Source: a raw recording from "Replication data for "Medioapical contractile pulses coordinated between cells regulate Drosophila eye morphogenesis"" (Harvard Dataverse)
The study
The authors film the apical surface of the retina in intact Drosophila pupae, through the opened pupal case, during lattice remodelling. The collection also holds laser ablations and Rho1-overexpressing eyes; it supplies the time-series behind the paper's core figures.

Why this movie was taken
It is one of the wild-type recordings, with no stimulus listed; wild type is inferred from the paper figure. Green is Utr-GFP (F-actin), magenta is Sqh-mCherry (myosin II), overlap is white; channel order is inferred from the file's colour tables. Each ommatidium has four central cone cells and two primary pigment cells, framed by secondary (edge) and tertiary (corner) lattice cells and bristles. Single merged view, 63x confocal, 0.071 µm per pixel (about 37 µm across), 67 frames about 20 s apart, about 22 min (timing from the file header, not otherwise confirmed). Age is not in the file; the paper's measurements are at 28 h after puparium formation. One plane per time point, probably a projection of a thin apical stack, so depth is lost. Brightness can change with bleaching or focus; it is not comparable between movies.

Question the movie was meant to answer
How are F-actin and myosin II distributed over the apical surfaces and junctions of the lattice cells, and what, if anything, changes over time?

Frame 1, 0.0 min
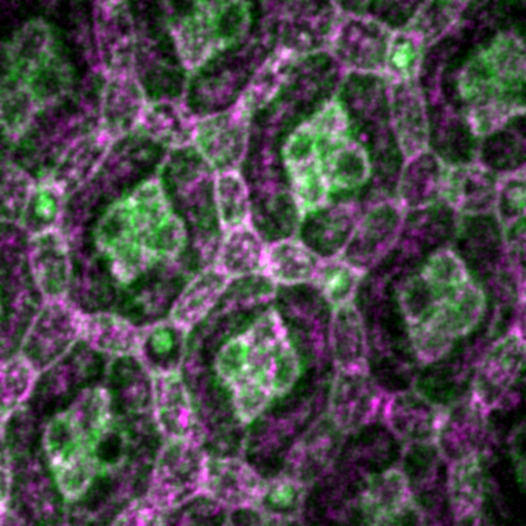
The pupal retina is an epithelium settling into a honeycomb, seen here at its apical face. In each ommatidium, four cone cells form a compact cluster rich in Utr-GFP-labelled F-actin, and two primary pigment cells wrap around it, their broad apices comparatively poor in actin with scattered Sqh-mCherry speckle. Lattice cells fill the space between ommatidia, and the dense round F-actin cores at some corners mark bristle groups.

Adherens junctions hold these cells together while actomyosin pulls on them. In other epithelia, myosin II filaments sliding F-actin along junctions shorten contacts, whereas medioapical networks pull the cell surface inward; adhesion, neighbours' tension and actin-driven protrusion oppose them. The recording can test whether these pools are steady or pulse, and whether cell shape follows.

At this moment the lattice is largely ordered but probably unfinished: many edges are one cell wide, yet lattice cells range from slim and elongated to broad and polygonal. Both markers outline their contacts, often as paired lines flanking a narrow cell, and also form a patchy mesh across their apices. Myosin is uneven, with dense foci at some vertices and in some lattice cells, suggesting that contractility differs locally. One frame cannot show whether those foci are transient.

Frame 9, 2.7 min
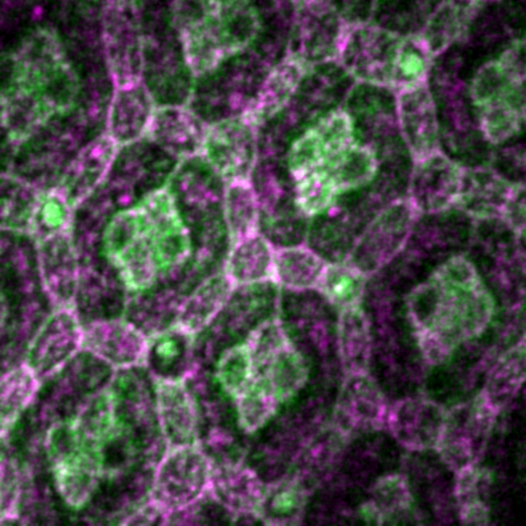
Lattice-cell actomyosin is being redistributed within minutes while the cell arrangement holds, as expected if contractile networks keep assembling and disassembling against stable adhesion. I see no clear neighbour exchange, and the cone-cell clusters and bristle groups keep their places apart from a shared drift of the tissue.

Sqh-mCherry foci have different lifetimes. The strong patch in the secondary cell below the ringed bristle stays bright for a minute, weakens at 1.3, brightens again at 2.0 and is gone by about 2.5 min, so that site is fed more than once. The paired foci toward the lower-right corner of the lattice stay dense past 2 min before weakening, and myosin at the vertices of the central lattice cells outlasts much of the speckle across their apices. This suggests short-lived medioapical assemblies alongside steadier junctional pools, but does not establish regular pulsing.

Neighbouring lattice cells are already changing apical size in opposite directions. The corner cell left of the ringed bristle shrinks from about 13.6 to 12 µm² as its apical myosin becomes somewhat denser, while the flanking cell between it and the bristle widens. Contraction in one cell may be stretching the next, and opposite changes in adjacent cells are hard to explain by focus alone. Small myosin puncta also come and go in the primary pigment cells, without visible deformation of those cells.

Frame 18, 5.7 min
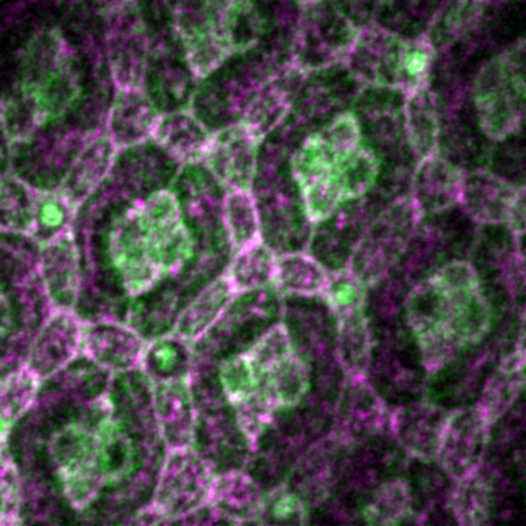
Lattice-cell myosin is repeatedly assembling and dispersing while neighbours trade apical area without exchanging contacts. The secondary cell below the ringed bristle shows the myosin best: a compact Sqh-mCherry focus sits mid-apex at 3.3 min, shrinks by 3.7, is gone at 4.0, reappears nearer the cell's far end at 4.7, and is mid-apex again at 5.7. Its changing position favours fresh medioapical assembly over one flickering structure. This looks pulse-like, but is too irregular to call periodic, and the cell's width shows no consistent constriction with each focus; adhesion and neighbours' tension probably limit the deformation.

The corner cell left of the bristle does deform: it reaches about 11 µm² near 5 min, almost a fifth smaller than at the start, while the flanking cell beside it broadens by roughly a quarter over this interval. The pairing suggests that one cell's contraction is taken up by the other.

Junctional pools are steadier but not fixed: myosin strengthens where the central vertical secondary cell meets the corner cell below it and stays strong through 5.7 min. Cone-cell borders also gain brief foci, clearest around 3.7 min.

The paired foci toward the lower right, which I described as weakening, are prominent again at 4.0 and 5.3 min, so that site is maintained or recharged.

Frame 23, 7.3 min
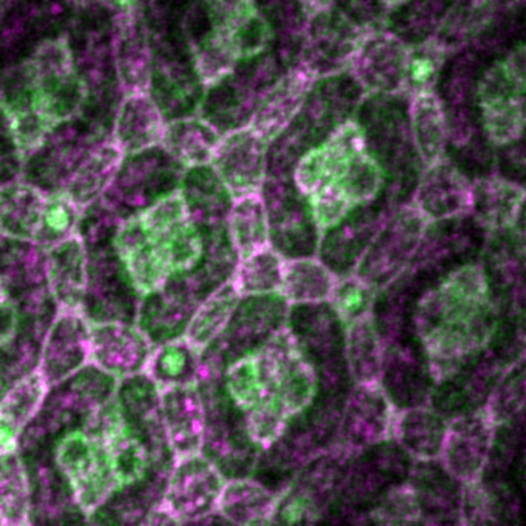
Medioapical myosin in the lattice is assembling again after a pause, and neighbouring cells do so on different schedules. In the secondary cell below the ringed bristle, the compact Sqh-mCherry focus of 5.7 min has dispersed by 6.0, and only fine speckle remains through 6.7. A new focus forms beside the cell's long edge at 7.0, joined by others at 7.3. That quiet spell of about a minute and the new positions again favour fresh assembly, probably from local myosin activation. The cell still does not narrow as the foci form, so they are too weak, too brief or too well resisted to reshape it here.

The lattice cell on the bristle's other flank gathers apical myosin puncta by 7.3 min, and the corner cell beyond it re-expands from about 11.5 to 13 µm², so its earlier shrinkage was reversible. The cell to the right of the central corner cell loses apical myosin and looks rounder; relaxation could explain that, although outlines sharpen widely at 7.3, so a focal shift is possible.

Toward the lower right, the paired foci fade through 7.0 min and leave a diffuse, actin-rich contact at 7.3, while an edge on the opposite side of the same small round cell becomes loaded from about 6 min. That cell appears to shift its contractile load from one contact to another.

A primary pigment cell keeps a myosin punctum beside the bristle from 6.0 to 7.3 min, so not all puncta there are fleeting. Cell contacts remain unchanged.

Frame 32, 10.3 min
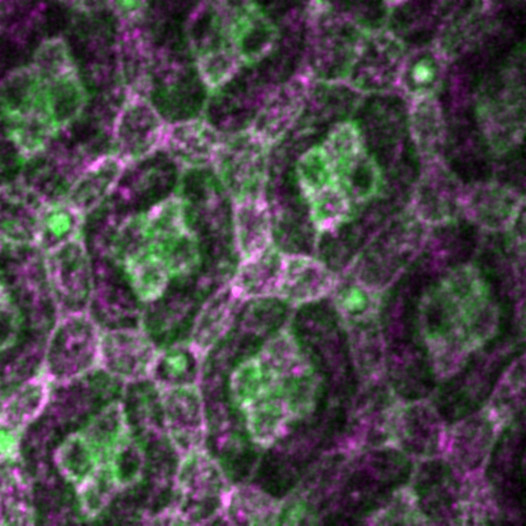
Medioapical myosin in the lattice goes through another short assembly and dispersal, while junctional myosin nearby lasts longer, strengthening the case for two pools with different turnover. In the secondary cell below the ringed bristle, the foci of 7.3 min dwindle by 8.0 and a punctum sits at the cell's edge at 8.3. A compact Sqh-mCherry focus then forms in the half nearer the bristle at 9.0, weakens through 9.7 and is gone by 10.0. Each such assembly lasts about a minute. The flanking lattice cell's puncta disperse from 7.3 to 8.0.

The flanking cell's border with the corner cell keeps enriched myosin, dipping around 9.0 and recovering by 10.0 before weakening at 10.3, and an edge of the secondary cell farther down the lattice stays strongly loaded. Steadier anchoring at adherens junctions probably explains this. The corner cell keeps expanding, to about 15 µm² at 9.3 min, a third above its smallest size, and its border with the flanking cell is long, about 2.5 µm near 8 min. It then begins to shrink slightly, as expected of a cell that alternates between contraction and relaxation.

The central corner cell is small, a little over 8 µm², when its apical myosin peaks near 9 min, and enlarges as that myosin begins to disperse; its right-hand neighbour regains an apical actin-myosin mesh by 10.3. Softer outlines across much of the tissue mean focus may contribute.

The primary-cell punctum beside the bristle is gone by 8.3 min. Neighbour relations hold.

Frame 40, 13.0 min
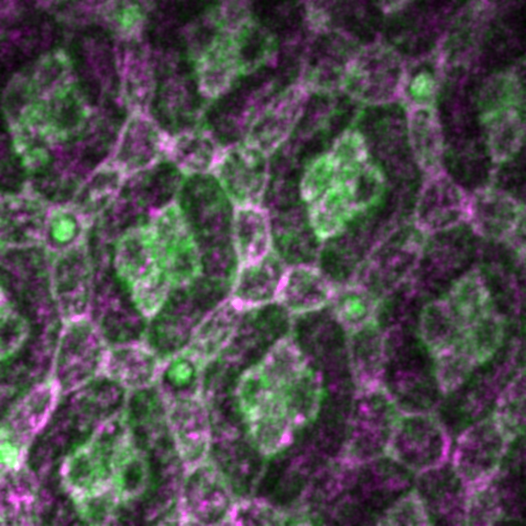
Lattice-cell myosin is recharging, with the clearest gains at short contacts between lattice cells. Where the corner cell left of the ringed bristle meets the secondary cell above it, Sqh-mCherry builds from weak at 10.3 min to a dense band by 11.7 and stays strong through 13.0. The corner cell's top looks slightly narrower by 13.0, so the junction may be tightening. The central corner cell's contact with the cell to its right also loads, from about 10.7 min, and remains dense at 13.0. Myosin on the left corner cell's border nearer the bristle weakens around 12 to 13 min; junctional pools therefore also turn over, just more slowly. The flanking cell on that border shrinks by about a fifth, from near 11 to 9 µm², and their shared contact shortens to about 1.5 µm.

Medioapical foci return below the bristle: after a largely diffuse spell from 10.0 min, two appear at 12.7 and one remains clear at 13.0. The lower-left secondary cell gathers apical foci from about 11 to 12.7, which then largely disperse while its loaded edge persists.

Toward the lower right, two parallel myosin lines about 0.7 µm apart now form on the far side of the small round cell, opposite the contact whose paired foci dispersed around 7 min. One line is clear by 10.7 and its partner by 12.0, suggesting that both cells load that boundary in turn. The contact pattern is otherwise unchanged.

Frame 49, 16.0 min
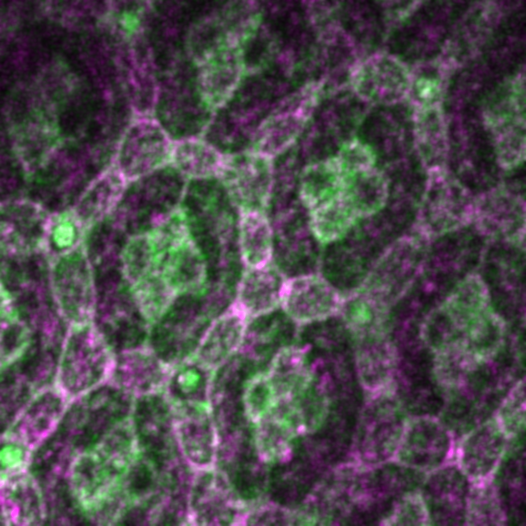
Junctional myosin is now being unloaded at several contacts that had looked stable, so the junctional pool also cycles, over several minutes, while other loaded contacts shorten. Where the corner cell left of the ringed bristle meets the secondary cell above it, Sqh-mCherry stays dense through 14.0 min, then fades and is faint by 15.3. The same cell's border nearer the bristle reloads from 13.3 min, stays enriched and shortens to about 1 µm, so the cell loads its contacts independently; the cell's apex peaks at about 15 µm² near 14 min and then begins to shrink. The central corner cell's contact with the cell to its right stays dense as it roughly halves, from about 2 to 1 µm. Contractile myosin probably drives that shortening, though crowding of myosin onto a shorter contact could also keep it bright. The lower-left secondary cell's long edge, which I called persistent, thins by 14.0 as foci scatter across the apex.

Below the bristle, the medioapical focus disperses by 13.7, a new one appears near the cell's side at 14.3, and it is gone by 15.0.

The upper-left corner cell loses dense myosin at its contact with the secondary cell to its right and its apex grows by about 15% by 16.0. Lower tension there could explain this, but outlines sharpen in several cells, so focus may contribute. Neighbour relations still hold.

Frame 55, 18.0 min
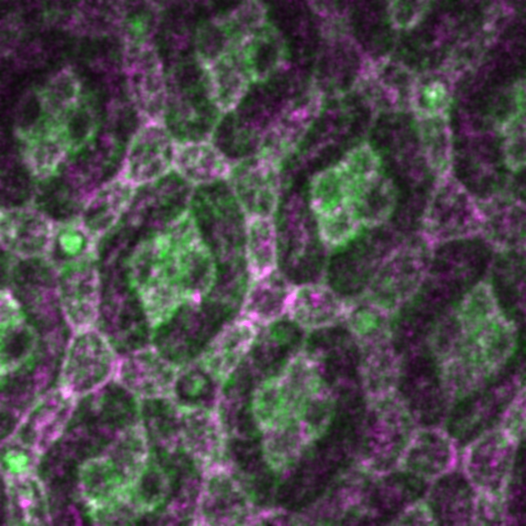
Lattice-cell myosin stays concentrated at the contacts of the central corner cell while it disperses near the ringed bristle, so neighbouring cells still run on separate schedules. The central corner cell's contact with the cell to its right keeps dense Sqh-mCherry throughout, strongest around 17.3 to 17.7 min, and remains short at about 1 µm. By 18.0 some apical myosin has also risen inside both cells, yet the corner cell's area stays near 9 µm². The loaded contact has therefore shortened without the whole apex constricting, which fits junctional rather than medioapical tightening.

The lattice cell left of the ringed bristle is rich in apical myosin around 17.0 to 17.3 min, then loses much of it. The corner cell beyond shrinks again, from about 13.6 µm² at 16.0 to 12.3 at 17.3, as its apical myosin rises slightly; this is its second reversible contraction, after the one near 5 min. Its border with the flanking cell weakens at 17.7 but retains myosin at 18.0. Below the bristle, outlines blur and the bristle's actin core dims, so a local focus shift could exaggerate the dispersal.

Cone-cell borders again gain and lose foci, and the paired edges toward the lower right remain loaded. Neighbour relations hold.

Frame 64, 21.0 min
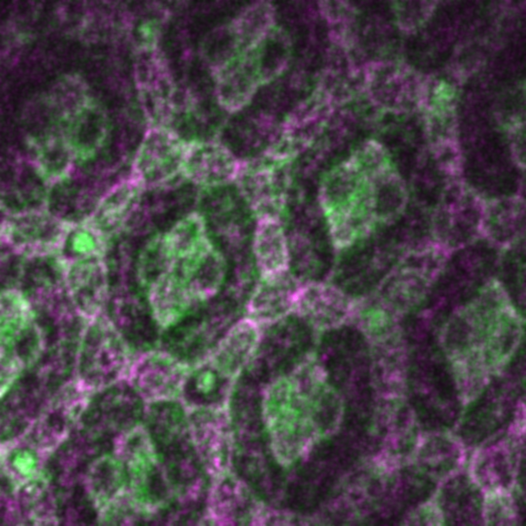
Lattice-cell myosin is recharging left of the ringed bristle, reversing the dispersal seen at 18 min. In the flanking lattice cell, apical Sqh-mCherry foci appear by 18.7 min and peak by 19.0. Its border with the corner cell beyond, never emptied, reloads from 18.7, is dense by 19.3 and is strongest at 20.3 to 20.7, as the flanking cell's apical foci decline. The band extends along that cell's edge with the primary pigment cell. By 20.7 the corner cell also gains apical myosin beside the contact. Medioapical myosin may be feeding or flowing into the junction, but the two overlap in time and frames this far apart cannot distinguish that from local activation on both sides. The flanking cell looks rounder from 19.3 to 20.7, so some brief tightening is possible. The corner cell meanwhile re-expands, from about 12.3 µm² at 19.3 to 14 by 21.0, so its contraction again reverses even as one of its borders is most heavily loaded.

The central corner cell's contact with the cell to its right stays enriched, though less dense than at 17 to 18 min. Outlines soften widely by 21.0, so I cannot judge whether that cell has changed size.

One myosin focus at a cone-cell cluster's edge lasts throughout, so not all cone-cell foci are brief. Neighbour relations hold.

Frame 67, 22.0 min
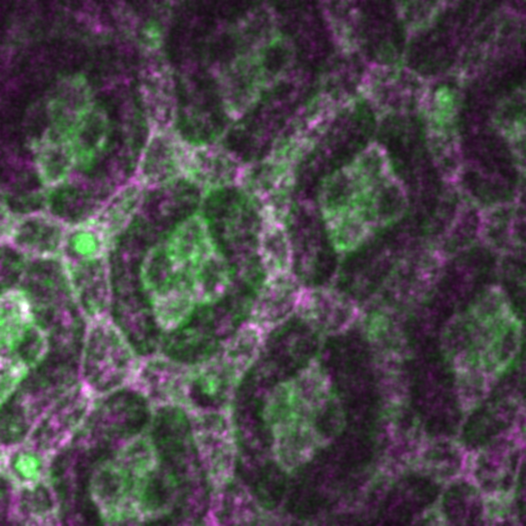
Lattice-cell myosin left of the ringed bristle is now spreading back across the apices as the most heavily loaded contact discharges. The corner cell's border with the flanking cell, at its densest around 20.7 min, drops by 21.0 and becomes a broad, diffuse zone through 22.0. Sqh-mCherry instead rises gradually across the corner cell's apex from 20.3 to 22.0 and in the flanking cell by 21.7, and the vertex shared with the lower-left secondary cell becomes dense again. The myosin could be redistributing from junction to apex or assembling afresh; no flow was traced, and a focal change could also spread junctional signal across the apex.

The corner cell becomes sharply polygonal with nearly straight sides and is still enlarging, to about 14.7 µm², rather than constricting. Release of the loaded border while the other edges stay taut could explain this, although outlines sharpen here while blurring toward the right and the bristle core loses definition, so a focal change probably contributes.

The central corner cell's contact with the cell to its right is still enriched but diffuse. Across 22 minutes, myosin has repeatedly redistributed and the left corner cell has twice shrunk and re-expanded, without an identifiable neighbour exchange.

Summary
The pupal retina is held in a honeycomb by adherens junctions while actomyosin pulls on cell surfaces and contacts. F-actin is dense in the cone-cell clusters and bristle cores. Lattice cells carry F-actin and myosin II both at their contacts and in medioapical meshes.

In the secondary cell below the ringed bristle, myosin foci assembled and dispersed repeatedly: present at 0 to 2.0 min, at 3.3, gone at 4.0, back at 4.7 to 5.7, sparse around 6.0 to 6.7, back at 7.0 to 7.7, at 9.0 to 9.7, at 12.7 to 13.0 and at 14.3 to 14.7. Junctional myosin usually lasted longer but also turned over. The contact above the left corner cell loaded by 11.7 min and faded from 14.3 to 15.3. The central corner cell's contact with its right neighbour was dense at first, weaker around 7 to 9.5 min, and dense again from about 11 to 18 min, shortening from about 2.3 to 1 µm over that time.

Cells also changed size reversibly. The left corner cell went from about 13.6 to 11 µm² near 5 min, to 15 at 9.3 and 14, to 12.3 at 17 to 19, and back to 14.7 at 22. The flanking cell widened as the corner cell first shrank, then shrank between about 9 and 14 min. I identified no neighbour exchange. Adhesion and balanced tension probably limit net deformation.

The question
The movie answers this partly. Distribution is clear: F-actin and myosin II share lattice contacts, often as paired lines, and form patchy apical meshes (0.0, 5.7, 13.0 min). Myosin is uneven between cells and between contacts of one cell. It also changes clearly: medioapical foci turn over within about a minute or two, whereas junctional enrichment often lasts several minutes (3.3 to 8.0, 11.7 to 14.0 min). Apical areas of lattice cells rise and fall by tens of percent over several minutes. This fits other work on this tissue, where lattice cells show pulsed medioapical actomyosin from about 26 h and oscillating junctional contraction and growth (PMC12848579). A fixed period is not shown: 22 minutes holds only about two cycles of the corner cell. Apical myosin density did not follow area consistently across cells, and focus varies, especially at 7.3 and after 20 min. F-actin turnover was harder to judge than myosin. Localization alone does not measure tension.

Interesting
1. One cell loads its contacts on separate schedules. The left corner cell's upper contact was faint by 15.3 min while its border nearer the bristle reloaded from 13.3. Likewise, a small round cell toward the lower right lost paired myosin foci on one side by 7.3 min and carried paired lines on its opposite side from 12.0. Local Rho1 activation could explain this. Moderately sure; test with a Rho1 activity sensor, per-contact intensity traces and laser ablation.

2. Medioapical and junctional myosin may exchange. Left of the ringed bristle, apical foci in the flanking cell (18.7 to 19.0 min) preceded peak loading of its border (20.3 to 20.7), which then discharged while apical myosin rose in the corner cell (21.0 to 22.0). Flow or independent activation would fit. Low confidence, as the two overlapped and focus also shifted; test with faster z-stacks, flow tracking and photoconvertible myosin.

3. Adjacent lattice cells may trade apical area: as the left corner cell shrank by almost a fifth by 5 min, the flanking cell widened. Mechanical coupling would explain this. Fairly sure of the first change, unsure of the coupling, since later changes were not always opposite; segment all cells in several eyes at high frame rate, then ablate one medioapical network and follow its neighbour.

